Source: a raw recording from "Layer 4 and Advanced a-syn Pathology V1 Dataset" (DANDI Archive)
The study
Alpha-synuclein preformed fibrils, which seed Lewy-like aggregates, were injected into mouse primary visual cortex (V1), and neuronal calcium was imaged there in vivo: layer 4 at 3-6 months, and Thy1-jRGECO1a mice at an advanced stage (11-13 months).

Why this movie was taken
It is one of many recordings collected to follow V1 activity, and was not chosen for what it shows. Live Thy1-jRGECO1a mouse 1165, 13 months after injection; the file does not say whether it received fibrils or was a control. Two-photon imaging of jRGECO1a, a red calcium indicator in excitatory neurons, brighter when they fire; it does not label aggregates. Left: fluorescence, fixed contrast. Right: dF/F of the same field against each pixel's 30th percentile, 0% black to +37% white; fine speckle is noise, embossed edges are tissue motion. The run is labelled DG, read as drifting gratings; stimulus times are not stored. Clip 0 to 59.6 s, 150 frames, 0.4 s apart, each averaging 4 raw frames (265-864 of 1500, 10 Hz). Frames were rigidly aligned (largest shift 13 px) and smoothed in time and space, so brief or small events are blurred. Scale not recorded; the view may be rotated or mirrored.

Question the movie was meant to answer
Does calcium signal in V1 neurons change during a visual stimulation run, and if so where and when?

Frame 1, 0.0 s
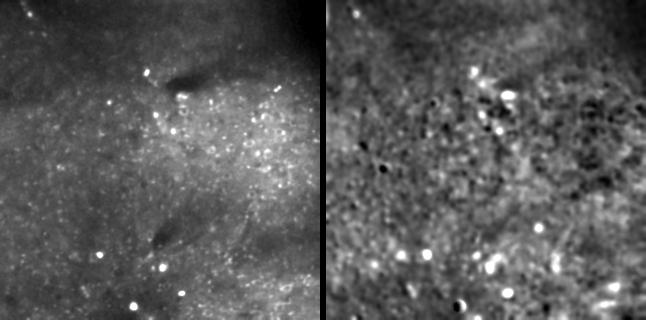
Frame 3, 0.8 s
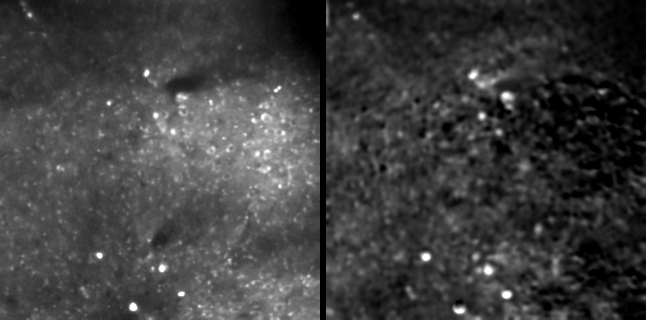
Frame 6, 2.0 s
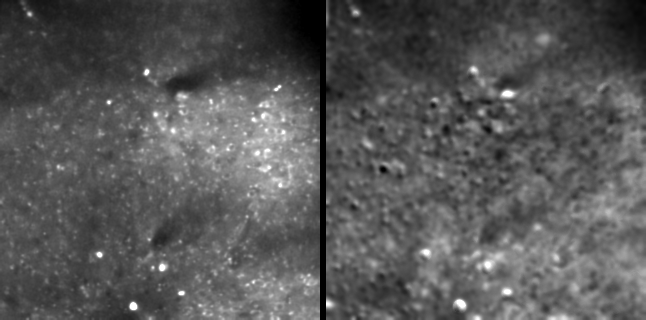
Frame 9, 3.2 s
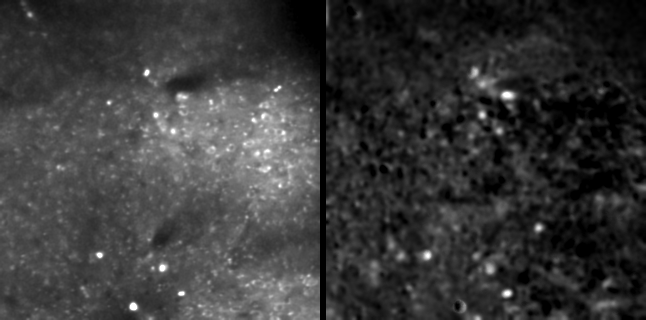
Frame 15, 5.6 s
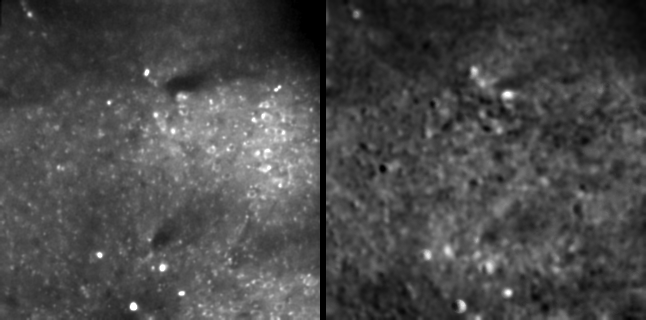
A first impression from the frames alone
Two groups of neurons may fire about half a cycle apart within the suspected 4 s rhythm. Seen: the neuron right of the lower vessel is up near 2.8, 10, 14-15, 18, 22, 26, 34, 38, 46 and 50.4 s, about 2 s after multiples of 4 s. The ring-shaped soma peaks near 9, 25, 36 and 44 s, and a lower-right cell is bright at 0.0, 20.4 and 35.6 s, so both sit near multiples of 4 s or just after. The 20.0 s volley belongs with the second group, and the upper right-hand cells at 6.4 and 50.4 s with the first. Inference: if the cycle is the stimulus, the groups could be onset- and offset-preferring cells, or one visually driven and one linked to movement, which also tends to fall near the first phase. The notes report the 4 s spacing but not opposite phases. The groups were picked after seeing the data, some events last longer than half a cycle (the ring soma at 11.6-13.2 s), and many first-group events coincide with movement.

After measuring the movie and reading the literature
Neighbouring visual neurons fire at different stimulus-cycle times
During a likely moving-stripes test, five of 31 active neurons in a mouse's visual cortex kept time with a repeating 4-second cycle, three of them in mid-cycle and two near its start, and the rhythm was missing when the same patch was filmed without the test.

What is missing comes first. Stimulus times, direction order, running records and treatment are not stored, so onset versus offset, movement versus vision, and any role of alpha-synuclein cannot be tested. The consistency test restricted to wholly clean cycles reached only p=0.07, and no other movie repeats the split cleanly.

The reader proposed two sets of neurons about half a cycle apart in a 4 s rhythm. The rhythm is real and belongs to the stimulation runs. In this mouse's other grating run, 33% of global spectral power sits at 4.00 s; 609 has it, 445 weakly, and neither spontaneous run does. One spontaneous run images the very same field, where the cells are nearly silent. The rhythm is therefore probably the stimulus cycle.

Five of 31 active cells are individually locked to it: three near 2.3-2.4 s, including the reader's cell beside the vessel, and two near the start, including the lower-right cell. The vessel cell peaks mid-cycle in 13 of 15 cycles and in all seven cycles with clean test windows. Across 30 cells, first-half phase predicts second-half phase (0.45 against 0.07, p=0.002). Odd versus even cycles (p=0.004) and raw unsubtracted traces (p=0.0015) agree, as do event peaks (p=0.01).

Much does not fit the neat picture. The ring-shaped soma, a main example, is not significantly locked. Pooled events are not significantly two-peaked (p=0.16). Eight of ten testable cells keep their group, which is only p of about 0.07. A 3.0 s control reaches p=0.03. In 609, event timing is consistent (p=0.003), but trace consistency is stronger at 4.4 s than at 4 s; 445 also passes at 3.4 s; 517 has four cells of one phase.

Confounds remain partial. Movement clusters late in the cycle. A field-wide pulse at 2.0 s can create false antiphase cells after subtraction, and 23 of 31 cells come out start-phase with only two significant, so that group's size is not trusted. The pulse appears in dark tissue too, so stray monitor light or scattered fluorescence may feed it.

The best explanation is ordinary: visual neurons with different response timing. Activated and inhibited classes under periodic stimulation are described (PMC13496207), as are late responses (PMC4537103) and ON/OFF cells (PMC9072422). No paper for this dataset was found. This is a modest, expected property seen in a few cells of one clip.

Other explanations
1. Movement or arousal drives the mid-phase cells. For: seven of eight blur minima fall at phases 2.4-3.6 s (vector strength 0.66), and consistency weakens to p=0.07 in the 6 wholly clean cycles, though that also costs data. Against: the vessel cell peaks mid-cycle in 7 of 7 cycles with clean windows, and three mid cells are locked with blurred frames dropped. Arousal without image shift is untested. About 0.2 as the main cause of the mid group.
2. Surround-subtraction artefact. For: a field-wide pulse sits at 1.9-2.0 s; activity-blind sites split into both phases only after subtraction; 23 of 31 cells come out start-phase but only 2 of those are individually significant, so the start count is probably inflated. Against: start-phase cells have positive transients of 6-75%, and consistency holds in raw traces (p=0.0015). About 0.15 as the whole cause.
3. Monitor light reaching the detector. The pulse is present in the darkest tissue (3 units, 10 in the brightest); scattered fluorescence would do the same. It could feed the field-wide pulse, not cell-sized transients at different phases.
4. Chance or flexible analysis. Tests were chosen after seeing the data and are not corrected across analyses; a 3.0 s control reaches p=0.03. About 0.15.
5. Direction tuning with different kinetics rather than onset/offset classes: not separable without stimulus order; about 0.3.

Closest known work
Nearest: PMC13496207 (opened): visual and parietal cortex neurons under repeated audiovisual stimuli split into stimulus-activated and stimulus-inhibited classes. Same: periodic passive stimulation, two timing classes, two-photon. Differs: 0.2 s audiovisual stimuli, known timing. Left as new: only that a few cells in this particular field behave in a comparable way; no new principle.
PMC4537103 (opened): a grating flash gives early (0-0.3 s) and late (0.4-2 s) V1 responses. Differs: in the passages read, early and late depolarisation occur in the same neurons.
PMC9072422 (opened): mouse V1 cells are ON (27%), OFF (55%) or both (18%). Differs: receptive-field maps of luminance patches, not phase in a grating cycle.
PMC6181368 (opened): Thy1-jRGECO1a V1 responses to drifting gratings in eight directions. Same indicator and area; no offset or antiphase classes in the passages read.
PMC8643497 (opened): cortical dysfunction after striatal fibril seeding; no visual-stimulation timing in the passages found.

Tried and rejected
Pooled low-threshold pixel events: dominated by noise and movement volleys. Activity-blind ROIs: weak (half-half coherence 0.17 subtracted, 0.03 raw). Bimodality of pooled event phases: R2 p=0.16. Fixed delay from recording start to find onset: raw-time phase of the global pulse 0.43 s (main), 3.65 (517), 0.21 (445), 0.53 (609), not consistent enough. Replication claim for 609, made in my first draft: withdrawn as clean, because a 4.4 s control does better.
PROCESSING. Four-frame averaging and 1-2-1 smoothing blur timing by a few tenths of a second and cannot create a 4 s cycle or opposite phases. Exactly 10 display frames fit one cycle, but spontaneous 519 went through the same pipeline and shows none. Rigid alignment leaves residual motion; blurred frames were dropped. The clip is 60 of 150 s (600 of 1500 raw frames), so stability over the rest is untested. The 30th-percentile baseline affects only the right panel; traces were measured from the left.

